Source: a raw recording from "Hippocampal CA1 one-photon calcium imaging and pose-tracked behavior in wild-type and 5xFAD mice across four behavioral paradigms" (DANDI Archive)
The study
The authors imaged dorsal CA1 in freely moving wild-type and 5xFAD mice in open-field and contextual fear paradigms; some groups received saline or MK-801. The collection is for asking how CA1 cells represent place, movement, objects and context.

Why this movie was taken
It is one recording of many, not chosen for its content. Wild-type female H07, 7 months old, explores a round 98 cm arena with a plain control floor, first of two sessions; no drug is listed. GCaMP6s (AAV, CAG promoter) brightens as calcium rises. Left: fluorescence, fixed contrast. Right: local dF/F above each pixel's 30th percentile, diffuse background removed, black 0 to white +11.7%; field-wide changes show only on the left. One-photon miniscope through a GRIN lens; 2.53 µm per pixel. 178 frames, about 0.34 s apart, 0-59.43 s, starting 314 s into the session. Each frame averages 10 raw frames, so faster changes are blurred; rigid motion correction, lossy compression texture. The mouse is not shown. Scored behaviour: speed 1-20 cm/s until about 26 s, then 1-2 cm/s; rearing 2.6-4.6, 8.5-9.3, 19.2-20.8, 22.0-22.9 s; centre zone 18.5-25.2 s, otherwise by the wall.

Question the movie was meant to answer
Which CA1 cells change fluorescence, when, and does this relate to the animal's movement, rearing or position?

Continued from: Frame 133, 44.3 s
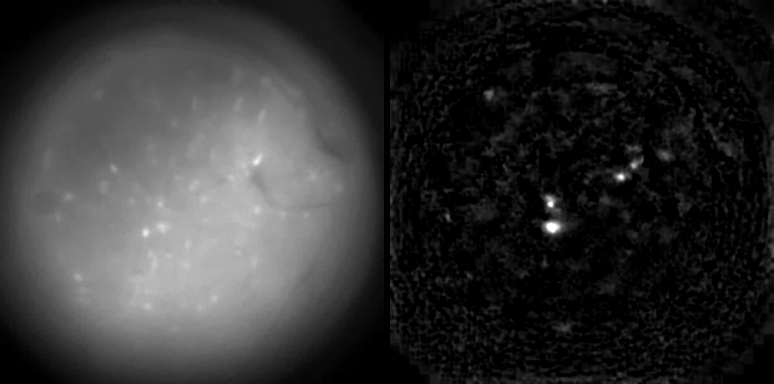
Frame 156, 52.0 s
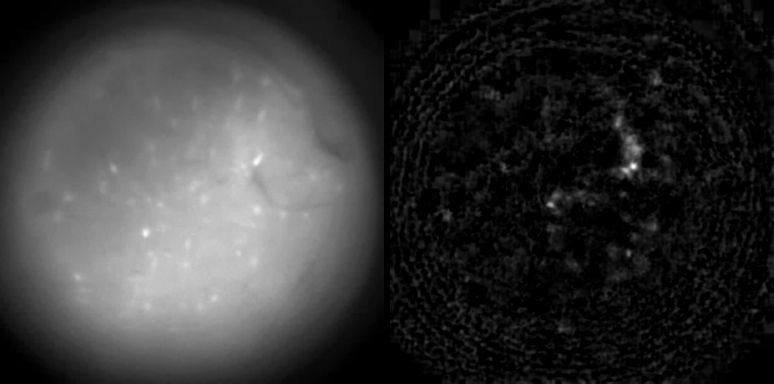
CA1 keeps turning over its few active cells while the mouse is nearly still. The neighbour below the compact central cell loses signal steadily from about 45 s and is nearly gone by 52.0 s, probably because firing tapers while calcium clears. The central cell outlasts it, so the two do not share every burst. The chain beside the fork fades by about 47 s.

Other cells then take turns. Sources below the round cell and beyond the lower elongated cell brighten by 46.0 s and 47.0 s; the latter is brief. A compact cell between the chain and central cell flares at 48.3-49.4 s. It lies about 40 µm from the one active at 39.3 s, so it is a different cell. Its area then becomes diffuse with several cores, one of them, at 50.7 s, at the earlier cell's position.

By 52.0 s, a bright core appears within the former chain, with haze extending beyond it, suggesting renewed firing. Raw fluorescence also rises, so neuropil, out-of-focus cells or focus change could contribute to the haze. These staggered bursts fit rest-related reactivation, but slow movement through place fields remains possible.

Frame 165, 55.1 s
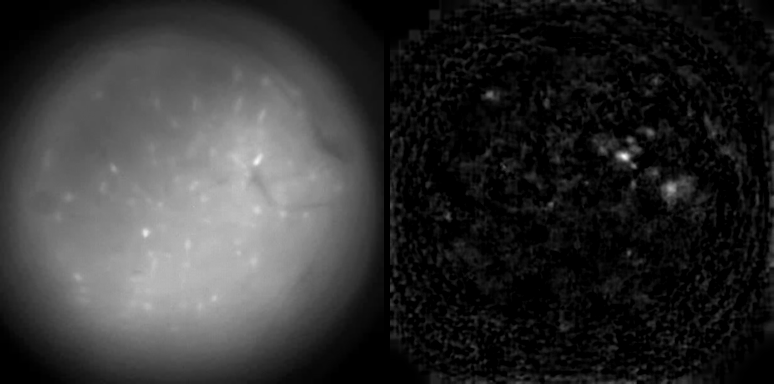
CA1 cells beside the vessel fork fire in a tight relay while the mouse stays nearly still. The core in the former chain is joined by a neighbour just above it at 52.4 s, and both are strong by 53.1 s. That neighbour matches in place and shape the cell that flared at 1.3 s and 27.2 s, but its former partner stays quiet this time. The neighbour fades first, while a third cell farther from the fork flares at 53.7 s and dims by 54.4 s. At 55.1 s another cell lights up between that third cell and the fading core. A nearby source keeps its position, so this is probably a separate cell rather than tissue movement.

Across the fork, a patch with a bright core and broad halo, absent at 54.4 s, appears by 55.1 s; an out-of-focus cell or neuropil could contribute. Opposite, a dim distant cell that had been raised on and off since about 44 s brightens again from about 53 s. Raw fluorescence falls meanwhile, so general brightening cannot explain these onsets. The haze beyond the chain disappears, fitting the shared-light or focus explanation.

At this speed the mouse covers only 3-6 cm, so reactivation during rest seems plausible, but overlapping place fields and independent bursts remain possible.

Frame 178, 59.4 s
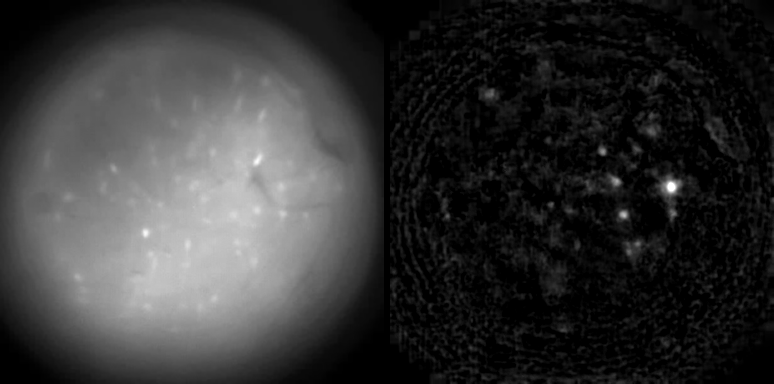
Several CA1 cells around the vessel fork probably fire almost together as the recording ends, unlike the staggered relay before. The relay cell lit at 55.1 s dims through 58.1 s and loses its distinct peak by 58.8 s, as expected when firing slows and calcium clears. The patch across the fork also weakens, then becomes a compact, near-ceiling spot at 59.4 s. It matches a sharp spot in raw fluorescence, so a cell probably lies within that haze. At least three other compact sources toward the central field emerge in the same 0.7 s.

In other work, sharp-wave ripples during rest recruit CA1 cells together, so one is a plausible cause, but ripples are not measured here. Raw fluorescence also rises and the fold edge strengthens, so a focus shift could have revealed some of these sources.

Across the minute, active cells change during movement and near-stillness. No consistent rearing response appears, and one centre visit cannot establish place tuning.

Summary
Dorsal CA1 cells fire in sparse, changing subsets. Spikes admit calcium, GCaMP6s brightens, and the signal fades over seconds as calcium clears, so it trails firing and blurs individual spikes. For about 27 s, a long-bright set (elongated and round cells near the vessels, cells across the field) stays above baseline, though a few members begin to fade earlier. Others flare briefly: one beside the lower elongated cell at 6.4 s, near standstill; one beside the close pair at 15.4 s, during a 16 cm/s run; and one farther from the vessels at 18.8 and 22.2 s, in the centre zone. As the mouse slows near 26 s, two neighbours that had flared together at 1.3-1.7 s flare again, one bursting every two to three seconds to 35 s. The long-bright set declines to near baseline by 36.6 s. From about 38 s, only five to eight sources are active at a time, against about thirty before, including a relay beside the fork at 52.4-55.1 s and several cells together at 59.4 s. In other work, place coding dominates running and ripple-linked reactivation occurs at rest; either could contribute, but neither is identified.

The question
Partly answered. The movie shows which cells change and when, but not what drives them. Movement has the strongest association. Raw field fluorescence follows running speed: it dims at the 6-8 s near-stop, brightens in the runs near 11, 15 and 25 s, and drops by about a quarter within four seconds of the final stop. It then stays roughly level, so bleaching is not the main cause, and vessels and cell bodies stay about as sharp, so focus is unlikely to be. Another recording of this mouse dims when it stops, and another mouse's field brightens when it runs, so the link is not unique to this clip. Neuropil calcium is plausible, but blood absorption is not excluded. About half the sources share the long decline; others fire mainly at near-stillness. Rearing has no consistent response across four bouts. Position remains unresolved: the trio starts to fade before centre entry at 18.5 s, another cell flares twice inside, but there was only one visit and no position trace.

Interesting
First, many long-bright cells keep declining for about ten seconds after the stop, beyond what field dimming explains, while other cells still reach the display ceiling. They could be speed-modulated pyramidal cells or interneurons; CA1 parvalbumin and somatostatin cells rise with running speed (PMC10808551). Confidence is moderate for the decline, low for cell type. The brief stop at 6-8 s did not reproduce it beyond the shared dimming. Aligning traces to many stops and starts, with cell-type labelling, would test this.

Second, two neighbours about 80 µm apart flare together at 1.3-1.7 s and again about 0.7-1 s apart at 26.2-27.2 s, both times by the wall; one returns alone at 52.4 s. They could share a place field or belong to one assembly, or this could be chance. Identity is moderately secure, though a third source overlaps one of them; the link is weak. Source separation, full-rate data, a position trace and shuffled onset times would test it; simultaneous field-potential recording would reveal ripples.

Third, the round cell that is brightest in raw fluorescence away from the vessels is not wholly steady: its dF/F is faint at 0.0 s, clear at 22.5 s and absent at 59.4 s. High resting signal may mask its firing, or it may be overfilled with indicator. Its rise during the first rear coincides with a small tissue shift. Confidence is moderate that it varies, low on the cause. Longer traces and histology for nuclear filling would help.

